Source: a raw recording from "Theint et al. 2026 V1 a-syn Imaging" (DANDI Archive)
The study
Alpha-synuclein aggregates form in cortical neurons in Lewy body dementias. The authors inject primary visual cortex (V1) of Thy1-jRGECO1a mice with alpha-synuclein pre-formed fibrils, which seed aggregates, or a control solution, and image the awake mice through a cranial window over the following months.

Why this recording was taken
It is one of many, collected to compare spontaneous and visually evoked activity. Here mouse 973, awake and head-fixed, faces a black screen 3 months after injection; the file does not say which injection it got. Two-photon imaging of upper-layer V1; exact depth not given. Left: jRGECO1a fluorescence, brighter when neurons and their processes fire; it does not report aggregates. Right: same field, dF/F against each pixel's 30th percentile in this clip, black 0% to white +79%; faint flickering grain is photon noise. The clip is 59.6 s of a longer recording, 150 frames 0.4 s apart, each averaging 4 raw frames (10 Hz), so fast events are blurred. Pixels 1.1 µm. Frames were rigidly aligned; depth motion and bleaching are uncorrected. No stimulus times are given. The excerpt was not chosen for its content and may be uneventful.

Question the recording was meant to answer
What spontaneous activity do V1 neurons show, and does alpha-synuclein pathology affect it?

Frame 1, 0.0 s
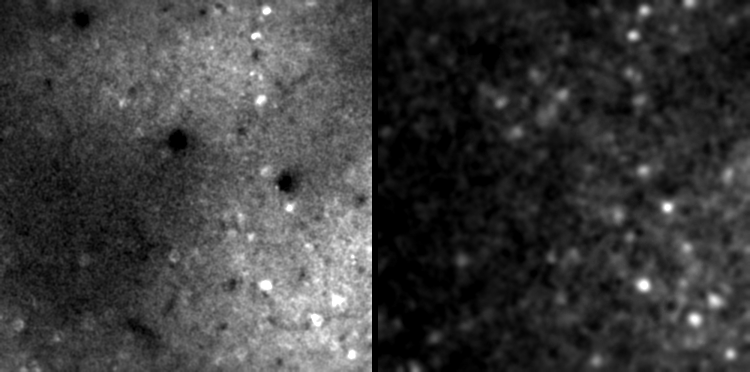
We are looking at upper-layer V1 in an awake mouse, where excitatory neurons sit in a dense felt of dendrites and axons. When a neuron spikes, voltage-gated channels admit calcium, which binds jRGECO1a and brightens it; in other Thy1-jRGECO1a mice the signal halves within about 110-180 ms [PMC6181368], so spikes in a burst merge into one transient in these 0.4 s frames. The diffuse glow is neuropil, summing many unresolved processes. Compact spots about 10-15 µm across are probably cell bodies, a few ring-like because the indicator is kept out of the nucleus; smaller dots may be dendrites in cross-section. The round dark holes are probably penetrating blood vessels, which carry no indicator.

With a black screen, firing should come mainly from recurrent, thalamic and arousal-related input. The experiment asks whether seeded alpha-synuclein aggregates alter that activity, but this animal's injection is unknown and aggregates are unseen.

At the start, a handful of cells, mostly on the side with brighter neuropil, stand well above their own baselines. Neuropil is already raised across the field, by roughly 15% on that side and 5% on the dimmer side. Few cells stand out on the dimmer side, though its low raw fluorescence, perhaps from vessel shadow or weaker expression, makes small transients harder to detect. One frame cannot show whether these cells are starting or ending a burst.

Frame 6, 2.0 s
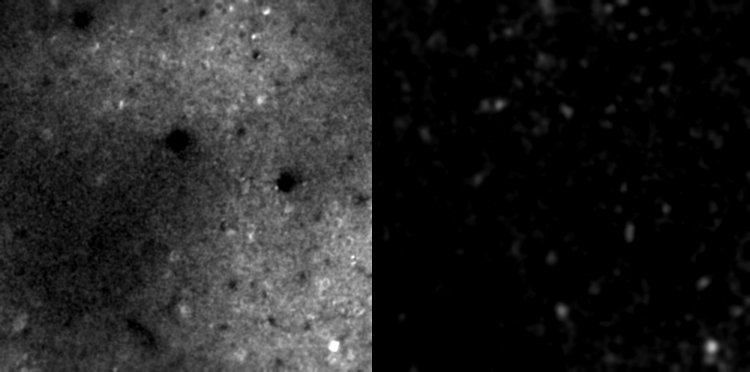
The network passed through a brief, shared bout of activity and then went quiet. Neuropil calcium rose across nearly the whole field by 0.4 s, stayed raised at 0.8 s, had mostly fallen by 1.2 s, and reached about baseline by 2.0 s.

Within the bout, neurons took turns: a cell beside a vessel peaked near 0.4 s and faded by 0.8 s, while a lower cell was strong through 0.8 s and had dropped sharply by 1.2 s. A neighbouring pair on the opposite side stayed active until about 1.6 s, and one cell near the lower edge is still bright now. The staggered peaks suggest overlapping bursts rather than one synchronous volley.

Shared recurrent or thalamic drive, perhaps with an arousal change, probably raised the neuropil. Uncorrected depth motion could contribute to the field-wide shift, but would not easily explain such different time courses.

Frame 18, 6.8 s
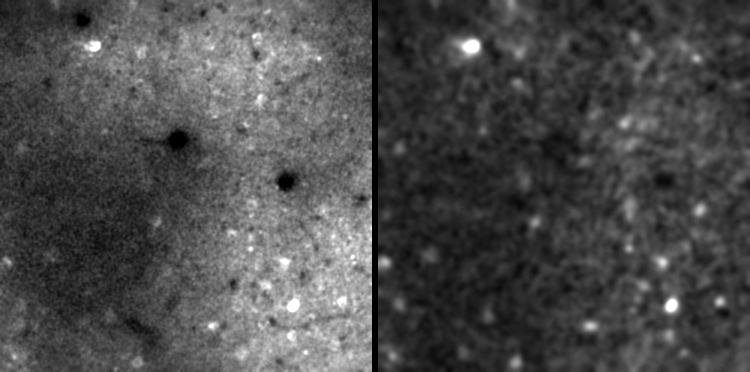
After the first bout the network sank into a deep lull, then re-entered a shared active state about as strong as the first. By 3.6-4.4 s neuropil calcium was about 15% below its usual level and nearly every neuron lay at or below baseline; the cell near the lower edge kept only a faint signal, probably from a few late spikes, since one transient should have cleared by then. A few cells stirred at 5.2 s. Neuropil had returned to about baseline by 5.6-6.0 s, as two upper cells fired, and climbed over the next two steps. At 6.8 s neuropil is raised everywhere, by nearly 20%, and many cell bodies stand above it, most strongly a cell near the upper vessel and one low on the brighter side, while the 6.0 s pair has faded. The active set is turning over.

Vessels keep their places and shapes, so tissue movement is unlikely to explain the rise, though a small change in depth cannot be excluded. Rising arousal could be the drive but is not recorded, and locomotion barely changed excitatory V1 firing in mice kept in darkness [PMC5030095]; spontaneous recurrent or thalamic drive is as likely.

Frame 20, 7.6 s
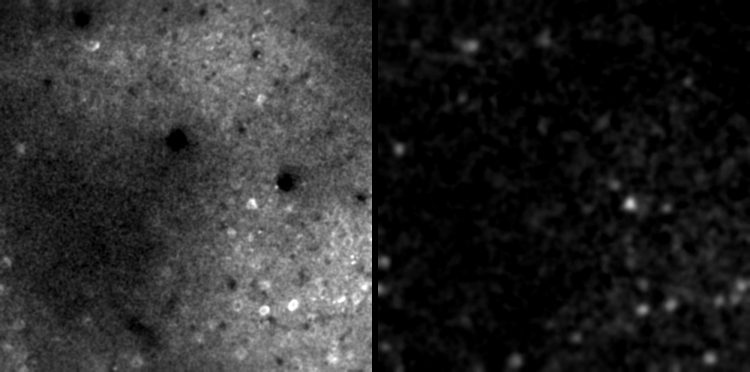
The second shared bout is ending, with a few neurons peaking late as the network drive collapses. Neuropil calcium halved by 7.2 s and is near baseline almost everywhere now, lingering slightly in the brighter lower corner. The cell near the upper vessel faded in two steps, roughly halving at each, and the strong low cell also declined. Since jRGECO1a in other Thy1 mice halves within 0.2 s [PMC6181368], that slower fade suggests firing that tapered off rather than stopping at once.

Two neurons peaked against the trend. One below the vessel on the brighter side, already rising at 6.8 s, reached its maximum at 7.2 s as the neuropil was falling, and remains the strongest cell now; another, above and beside the strong low cell, also peaked at 7.2 s and is already much dimmer. As in the first bout, individual bursts outlast or trail the shared rise, perhaps reflecting local recurrent input.

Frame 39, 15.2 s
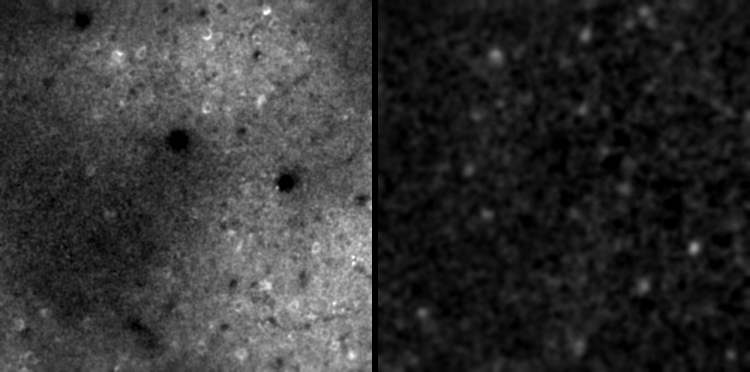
The network keeps switching between shared quiet and shared activity, with a partly changing cast of neurons. By 8.8 s nearly all cells and neuropil lay at or below baseline. At 10.0 s neuropil calcium was up across the field, with strong firing in two cells near the upper vessel, one between the central vessels and the strong low cell. By 11.2 s a different upper group led. Another lull at 12.8 s left one clear soma above the central vessel. Then neuropil jumped from well below baseline to about 12% above it within one 0.4 s step at 13.6 s, and has since settled to a modest plateau of 5-8% that still holds now, while most of the early bursts have ended.

Some neurons rejoin: two upper cells active at 11.2 s fell silent at 12.8 s and fired again from 13.6 s. Repeated common drive may be recruiting overlapping subsets through recurrent connections; arousal is one candidate, though unmeasured. Lulls about 4 s apart suggest a slow fluctuation, but too few cycles to call it a rhythm.

The whole-field dimming may partly reflect depth motion or blood-volume absorption, though neither would easily explain cell-specific turnover.

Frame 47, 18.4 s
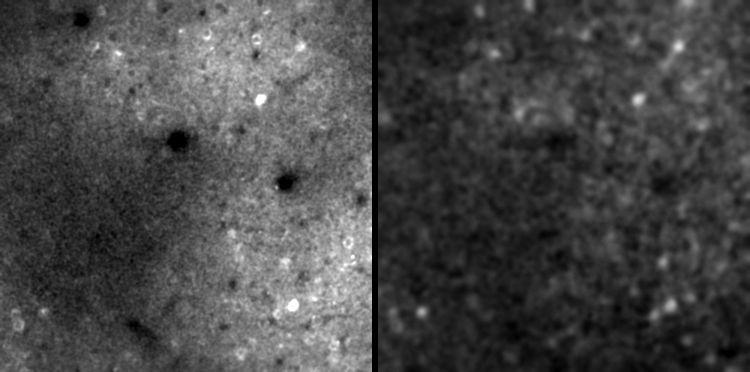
After the burst at 13.6 s the network idled in a modestly active state, dipped briefly, and is now entering a strong shared active state. Neuropil calcium stayed 4-8% above baseline until 17.2 s while a few cells burst strongly. The strong low cell led at 16.4 s; its immediate neighbour joined at 16.8 s and outlasted it at 17.2 s. A cell near the upper vessel fired repeatedly, strongest at 16.8 s and again at 18.0 s. At 17.6 s the neuropil fell below baseline, yet that cell, the neighbour and one near the right-hand vessel stayed bright. So somatic bursts do not require the field-wide drive; the neighbours' staggered firing may reflect local connections or shared input.

Neuropil then rose over two 0.4 s steps to about 17% above baseline at 18.4 s, most toward the top of the brighter side. Two upper cells fire strongly and the strong low cell has brightened again. Recurrent or thalamic drive could do this, with arousal a possible cause. Vessels hold their positions and outlines, so movement is not needed to explain the rise. The spacing of active states remains irregular.

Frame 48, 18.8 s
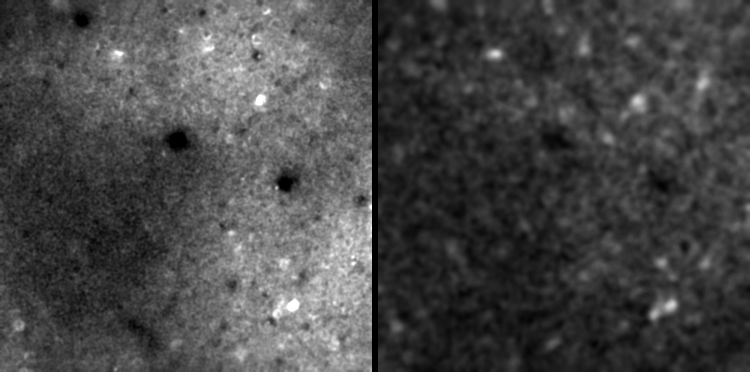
The shared active state holds, while its cast of neurons partly changes within 0.4 s. Neuropil calcium is still about 17% above baseline, as at 18.4 s, and highest toward the top of the brighter side. The upper cell between the vessels stays active. The strong low cell and its neighbour also remain raised, as they were around 16.8 s, which would fit shared input or local coupling. A cell near the upper vessel on the dimmer side has brightened again, and two more upper cells on the brighter side have switched on.

Two other cells, one upper and one low on the dimmer side, have lost two thirds or more of their signal above the neuropil. Calcium clearance alone could do that in one step, because jRGECO1a in other Thy1 mice halves within about 0.2 s of the last spikes [PMC6181368]. Vessels keep their shapes, so turnover of firing under sustained common drive is a simpler reading than tissue moving through focus, though a small depth change could still alter faint rings.

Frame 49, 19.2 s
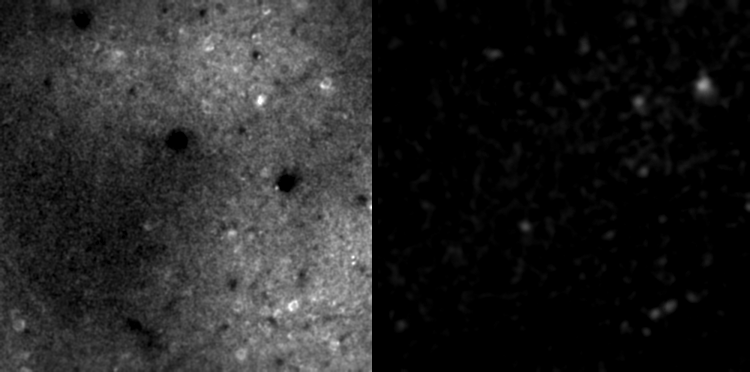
The shared active state has collapsed: neuropil calcium falls from about 17% above baseline to just below it within 0.4 s, the sharpest drop so far, and only a few neurons stay above it. The strong low cell and its neighbour drop together, leaving weak residual signals, and the cell near the top of the dimmer side has almost faded, as expected once firing stops. The upper cell between the vessels is declining more slowly.

One neuron further toward the edge of the brighter side outlasts the drive. It was already raised at 18.8 s and is now the strongest cell, so it probably fired late, as others did when the second bout ended. A small spot on the dim side is also slightly raised.

So fast a fall fits withdrawal of common drive better than a blood-volume change, which should take longer. The strong low cell now looks ring-like rather than filled, most simply because its cytoplasmic calcium is lower and its indicator-poor nucleus shows; a different optical slice is possible but less likely, as the vessels look the same.

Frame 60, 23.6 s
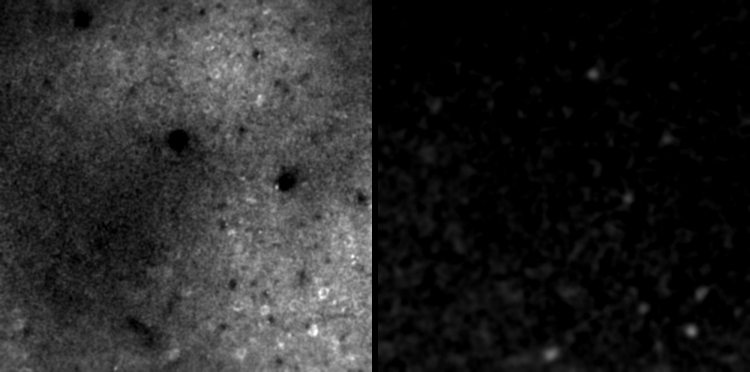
The network drops into a lull about as deep as the one near 4 s, fires a brief, weak shared active state, and is now stirring again. At 20.0 s nearly all neurons and neuropil lie below baseline, the neuropil by about 14%, and even the late-firing cell at the edge of the brighter side has gone dark. By 21.2-21.6 s neuropil calcium has risen only about 4-7%, with a strong burst at 21.6 s in a ring-like soma above the central vessel. At 22.0 s the rise leans toward the lower field; that soma has faded sharply while cells on the dimmer side take over. By 22.8 s the field is quiet again.

Now scattered cells, mostly low in the field, are active while neuropil is close to baseline. This may be a new onset or isolated firing.

Lulls less than 3 s apart argue against a fixed 4 s cycle. The rapid handover suggests brief common drive recruiting different subsets.

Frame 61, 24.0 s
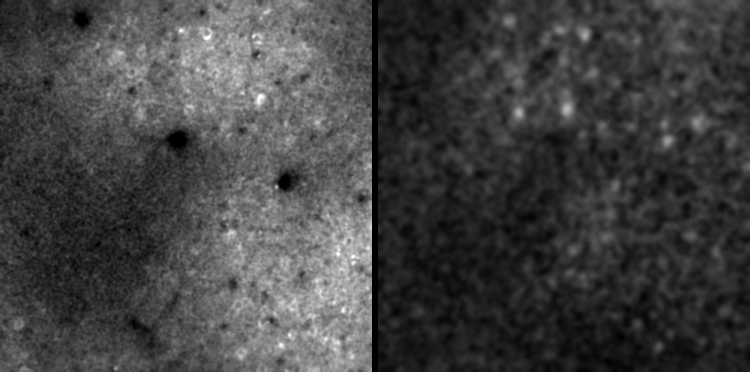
The network enters another shared active state, and activity passes from scattered low cells to an upper group. Neuropil calcium rises across the whole field within one 0.4 s step, by about 15%, somewhat more in the upper half than the lower. Two somata just above the central vessel now stand out, with weaker ones near the top and on the brighter side, consistent with common drive recruiting an upper group.

The scattered low cells seen at 23.6 s fade in the same step. They lose half or more of their signal, which is what jRGECO1a does in one frame once firing stops, and as calcium falls their rings sink into the brightened neuropil. Vessels keep their positions and shapes, so a large change of focal plane is unlikely, though a small one could alter faint rings. Because the low cells fired just before the network and dropped out as it came on, they were not clearly the onset I suggested.

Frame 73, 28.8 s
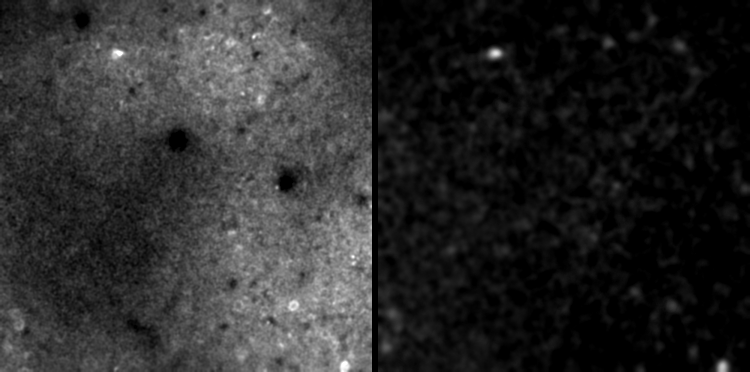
The state that began at 24.0 s settled rather than ending, surged once more, and has now drained to about baseline. From 24.8 to 26.8 s neuropil calcium held a plateau 5-7% above baseline while the two somata above the central vessel stayed active and a cell near the top burst strongly; scattered, mostly upper neurons fired through 26.4 s. At 27.2 s neuropil surged to about 14% as somata brightened from the top edge down the brighter side, including one between the central vessels and the strong low cell. Most had dimmed sharply by 28.0 s, consistent with brief common drive followed by calcium clearance.

One upper cell on the dimmer side was active before this surge, peaked within it, weakened at 28.0 s and brightened again by 28.8 s in nearly quiet neuropil, suggesting repeated bursts partly independent of that drive.

The low vessel branch stays visible throughout, making a focus jump less likely at 27.2 s. The strong low cell again looks filled when active and ring-like now, as expected if the ring marks lower calcium.

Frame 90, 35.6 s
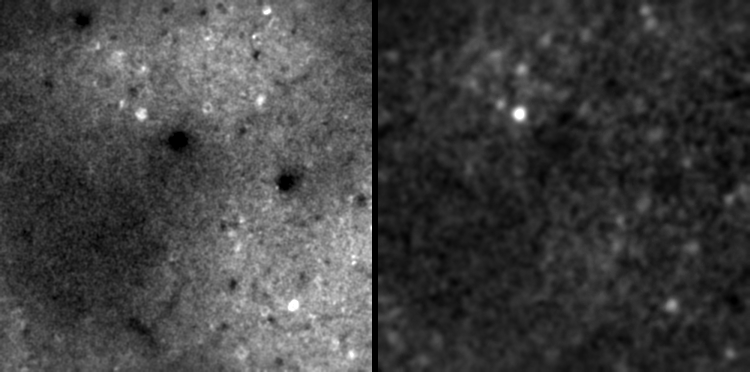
The network fell into another deep lull, then rebuilt an active state in fits and starts. The upper dim-side cell had faded by 30.0 s, and at 31.2 s virtually every neuron lay below baseline with the neuropil about 12% down, a little shallower than the lulls near 4 and 20 s. At 32.0 s scattered, mostly upper somata began to fire while neuropil calcium was low; it sank again at 32.4 s, jumped to about 10% at 33.2 s, fell back to baseline at 33.6 s, and only from 34.0 s held steady at 7-10%. It is higher now.

Within this state, a cell above the central vessel climbs from 33.2 s and is now strongest, probably through repeated spiking that adds calcium faster than it is cleared. A strong upper ring-like cell at 34.4 s has already faded. The strong low cell fired at 32.8 s, before the first neuropil jump, dropped out, and is bright and filled again now, so its bursts do not simply track the shared drive.

Waning inhibition or rising recurrent, thalamic or arousal-related drive could explain the recovery. The low vessel branch persists, though small focus changes could still affect the faint upper rings.

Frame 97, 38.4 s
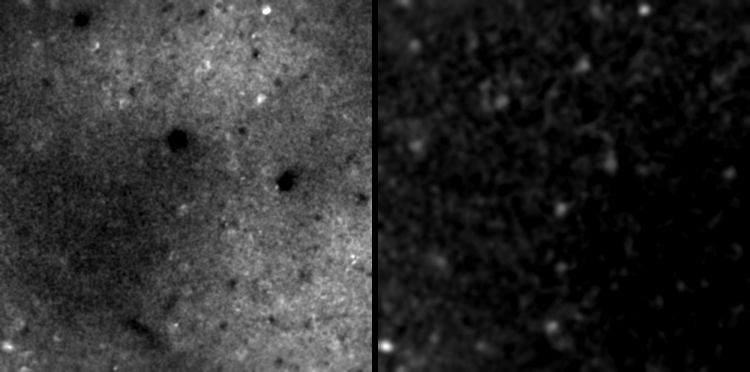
The active state hands over to lower neurons, dips, surges again, and then drains unevenly from the field. At 36.0 s the cell above the central vessel is fading while neurons lower down take over, including the strong low cell and one between the right-hand central vessel and it. Neuropil calcium then falls within 0.4 s from about 17% to 4% above baseline, yet this last cell is strongest at 36.4 s and stays strong at 36.8 s. Its long transient reflects continued spiking, since jRGECO1a would otherwise clear between frames.

By 37.6 s neuropil has surged back to about 18%, and the same cell is still active but dimmer, beside newly recruited neurons. That cell drops out at 38.0 s, while the neuropil is still raised, so its firing is not tied closely to the shared drive. Now the lower brighter side is near-silent, while weak activity persists toward the top and dimmer side and one soma near the lower edge has brightened.

Common drive may be withdrawing unevenly. However, the low rings fade from raw fluorescence by 38.0 s despite the persistent vessel branch, so tissue tilt or a small focus change may exaggerate that gradient.

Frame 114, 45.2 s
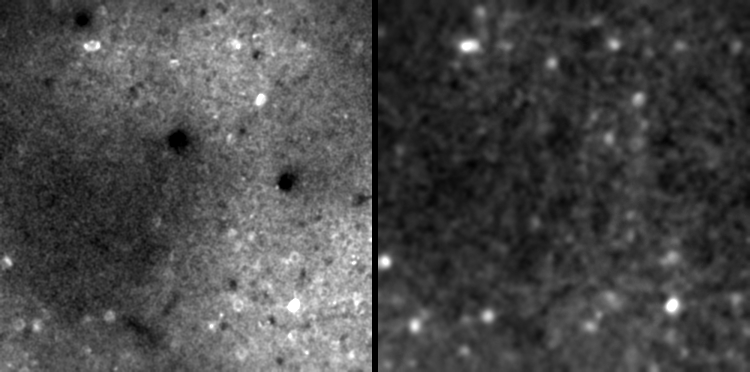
The network went quiet, then rebuilt an active state in steps over about five seconds. By 39.6 s the weak activity left on the dimmer side had gone too, and neuropil calcium bottomed out at 40.4 s, nearly 15% below baseline. The earlier uneven withdrawal therefore probably ended in field-wide loss of drive. The later neuropil recovery argues against bleaching.

At 40.8 s only a few somata fired. By 41.6 s neuropil calcium was moderately up, and a cell beside the right-hand central vessel and others low on the brighter side were active. Two of these persisted at 42.8 s as neuropil eased, suggesting sustained spiking. At 44.0 s the neuropil rise favoured the dimmer side and lower field, and a different group led. Now neuropil is raised everywhere, with strong bursts in a ring-like soma near the upper vessel and in the strong low cell.

Slowly rising drive, perhaps arousal-related, recruiting overlapping subsets is plausible. However, many low rings reappear between 44.0 and 45.2 s, so refocusing may exaggerate the final handover.

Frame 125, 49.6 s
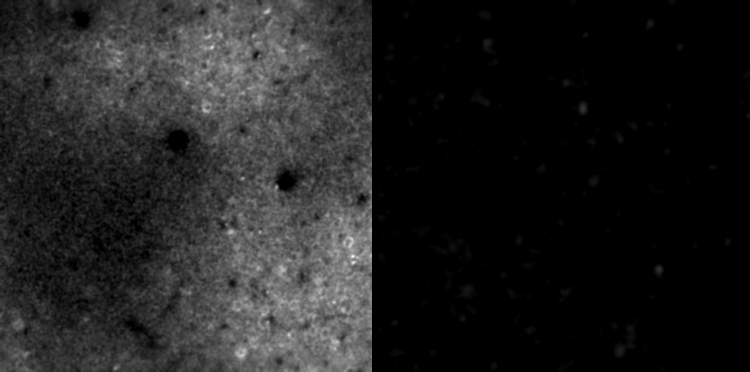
The active state ebbed, surged again without ever switching off, and only now gives way to a lull. From 45.6 to 46.8 s neuropil calcium held about 9% above baseline. The ring-like cell near the upper vessel and the strong low cell both dimmed and then brightened again by 46.8 s, so their renewed bursts preceded the next surge; the low cell was accompanied by a different, more distant neighbour than the one at 16.8 s. At 47.2 s neuropil rose to about 15%, most on the lower brighter side, where new neurons fired.

By 48.0 s most strong somatic bursts had faded while neuropil stayed 9-13% raised through 48.8 s, perhaps reflecting axonal and dendritic activity or unseen neighbouring cells. The strong low cell had again become ring-like, supporting the calcium reading. One upper cell that peaked at 46.4 s dimmed and fired again at 48.8 s.

Neuropil has now fallen from 9% above to 5% below baseline in a single step, and nearly all cells are dark, probably because common drive was withdrawn. This state lasted about eight seconds, far longer than the early bouts. The low vessel branch and a ring near the brighter edge persist, and the fall is too quick for a blood-volume change to be the main cause.

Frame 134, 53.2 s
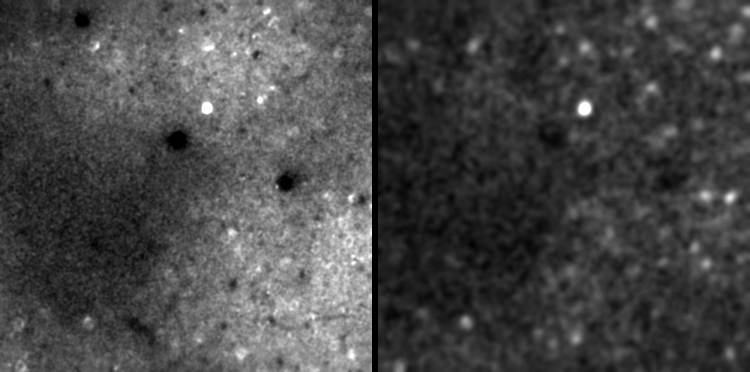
The network climbs quickly out of the lull, idles in a modestly active state with a changing cast, and is now surging. By 50.4 s neuropil calcium was back just above baseline, and from 50.8 s it held 6-10% above it. At 50.8 s a mostly upper group fires, including a cell above and beside the central vessel that stays strong at 51.2 s. At 52.0 s that group has gone quiet and several low neurons, mainly on the dimmer side, take over; one of them weakens and brightens again now.

A soma directly above the central vessel bursts at 52.8 s, when the neuropil rise is modest and greatest low on the brighter side. It is stronger still at 53.2 s as neuropil jumps to about 17% field-wide and other cells join, including two near the brighter edge. It was a dim ring at 49.6 s and now looks filled, consistent with high calcium, probably from sustained spiking. It probably responds early to rising drive rather than triggering the network.

Its ring was faint in between, so small focus changes may contribute, although the low vessel branch persists.

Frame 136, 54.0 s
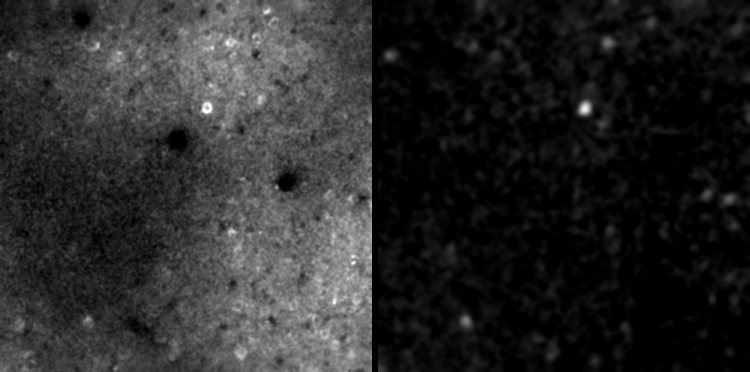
The surge proves brief: shared drive probably stops while a few neurons keep elevated calcium. Neuropil is still raised across the field at 53.6 s, then falls to about baseline within one 0.4 s step, fastest on the brighter side, where it had been highest.

The soma above the central vessel peaked at 53.2 s and lost only about a quarter of its rise by 53.6 s, then declines no further and remains the strongest cell. Because jRGECO1a halves well within one frame interval, it must still be spiking, at a lower rate. It now looks ring-like while still well above baseline, so a ring means less calcium than at the peak, not silence. The pair near the brighter edge fades more gradually, and the low dim-side cell holds a modest signal, while a cell near the top of the dimmer side brightened at 53.6 s and is nearly gone.

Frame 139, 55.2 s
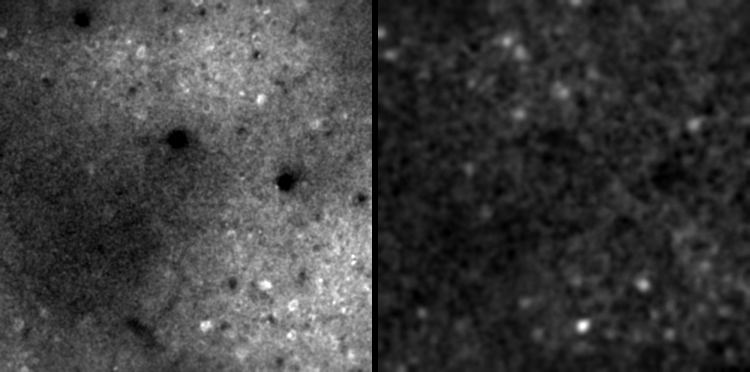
The network finishes its collapse in under half a second, then begins another shared active state from low on the brighter side. At 54.4 s virtually all neurons and neuropil lie below baseline. The soma above the central vessel falls to a faint, ring-like residue, so the late spiking that sustained it has probably stopped.

By 54.8 s a cluster of low somata, with one upper cell, rises slightly above baseline while most neuropil is still below it. Neuropil calcium then climbs across the field within 0.4 s. Two early risers become the strongest cells now, while most of the cluster barely exceeds the neuropil. Common drive probably reaches the more excitable or better-connected neurons first, though local recurrent excitation could amplify it.

The ring above the central vessel is lost by 55.2 s, so a small focus shift could contribute, though the vessels otherwise look unchanged.

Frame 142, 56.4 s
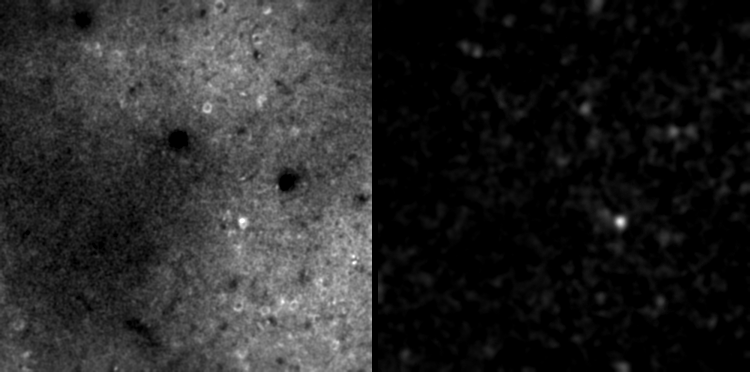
This active state hands over between neurons and then collapses, leaving one cell firing late. Neuropil calcium stays moderately raised through 56.0 s while the somata turn over. By 55.6 s the strongest low cell has dimmed by half, the other early riser has almost vanished, and the strong low cell has brightened, only to weaken again by 56.0 s. A soma between the right-hand central vessel and that group begins to rise at 55.6 s and jumps to the strongest signal at 56.0 s, with weaker cells near the top of the dimmer side and at the brighter edge.

Neuropil then drops to baseline within 0.4 s, but that soma keeps most of its signal. It is the cell that stayed bright through the neuropil dip at 36.4-36.8 s, so it may be inclined to keep spiking as shared drive fades; slow clearance is a weaker explanation, because most transients here lose nearly half their height per step.

